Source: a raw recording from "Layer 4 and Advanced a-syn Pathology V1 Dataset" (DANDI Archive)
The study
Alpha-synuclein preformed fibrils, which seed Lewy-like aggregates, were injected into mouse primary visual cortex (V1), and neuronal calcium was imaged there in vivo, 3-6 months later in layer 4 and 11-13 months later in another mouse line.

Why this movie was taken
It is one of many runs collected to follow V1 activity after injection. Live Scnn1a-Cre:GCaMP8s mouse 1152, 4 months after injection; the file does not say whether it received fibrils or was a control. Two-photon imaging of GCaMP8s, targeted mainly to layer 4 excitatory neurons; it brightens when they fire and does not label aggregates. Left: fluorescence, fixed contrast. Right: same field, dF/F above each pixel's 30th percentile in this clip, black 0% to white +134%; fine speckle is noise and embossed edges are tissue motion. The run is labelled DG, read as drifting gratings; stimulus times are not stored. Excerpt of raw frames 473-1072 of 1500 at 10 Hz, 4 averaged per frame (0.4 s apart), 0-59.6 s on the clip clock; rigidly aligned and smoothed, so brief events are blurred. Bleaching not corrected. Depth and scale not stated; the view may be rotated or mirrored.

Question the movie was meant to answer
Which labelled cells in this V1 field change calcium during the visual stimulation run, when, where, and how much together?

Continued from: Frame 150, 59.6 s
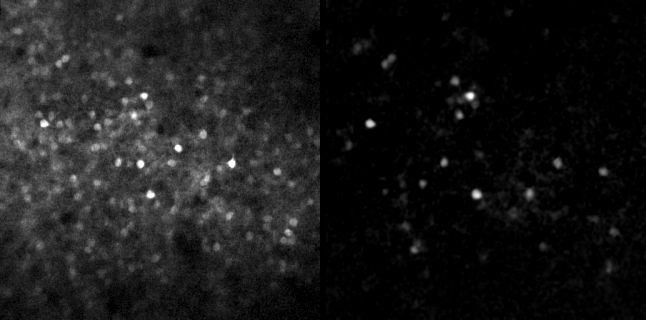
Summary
Layer 4 excitatory neurons of V1 receive thalamic visual input and excite one another, and GCaMP8s reports the calcium that enters when they spike. Over this minute, activity stayed sparse and kept changing hands. The network began nearly quiet (0.0 s), fell almost silent around 4.0-5.2 s, then engaged staggered small groups through 22.4 s, including a largely shared onset at 8.0-8.4 s and separate cells above centre and at the edge at 15.2 s. After another lull at 24.0-26.0 s, a side neuron dominated from about 28 s, and its neighbours took over by 37.2 s. A compact trio on the opposite side surged at 40.0-40.4 s and faded unevenly into a lull near 45.2 s. The same side neuron then led a widely spaced set from 46.4 s, joined at 47.2-47.6 s by a neuron below centre that stayed strong for the rest of the clip. After a partial lull at 52.4-52.8 s, a group above centre became active. The surrounding haze rose and fell more briefly, probably reflecting shared input or arousal, with some contribution from motion or focus.

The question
The movie answers this partly. It shows which cells change and when: scattered somata at 15.2 s, a side neighbourhood at 37.2 s, the side cell, the trio's members and a pair below centre at 47.2 s, and dispersed cells plus a local group at 59.6 s. Of 120 somata that changed most, typically about ten, and never more than 25 (42.4 s), stood clearly above the local haze at once. Coordination was loose: neighbours often overlapped, and distant cells rose nearly together at 50.4 s, but durations differed and no field-wide somatic volley appeared. The active set switched at irregular intervals, so no stimulus schedule could be inferred; visual drive, orientation tuning and spontaneous firing cannot be separated. Treatment is unknown and aggregates are unlabelled, so no fibril effect can be judged.

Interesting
Some cells returned together. Seven of the twelve most active neurons at 28-36 s, including the side neuron, were again among the twelve most active at 47.6-52.8 s, after a quite different set had taken over. A repeated stimulus or a recurring ensemble, as described in layer 2/3 of mouse visual cortex (PMC8376248), could explain this. Confidence is moderate, because two strong cells carry much of the similarity; many timed repeats and blank trials would test it.

Neighbouring neurons shared an onset but not a duration. Of the pair below centre that appeared at 47.2 s, one faded within seconds while the other remained strong at 59.6 s. Different recurrent drive, excitability or calcium clearance could explain this. I am fairly sure of the difference, not its cause; repeated timed gratings with targeted electrical recording would test it.

Lulls recurred with low haze. Three were nearly silent (4.0-5.2, 24.0-26.0 and 45.2 s), whereas at 52.4-52.8 s several neurons kept firing. They could reflect arousal or gaps between stimuli. I am moderately sure they are neuronal, since the field barely moved in the plane during them; pupil, running and stimulus records, with a calcium-independent reference fluorophore, would help.

Two central neurons were bright throughout yet rarely rose in dF/F, and one was dark there at 47.2 s. High expression, chronically raised calcium or tonic firing with brief suppression are possible. Confidence is low because motion could produce the dip; checking nuclear filling, repeat imaging and lifetime-based calcium measurement would distinguish them.

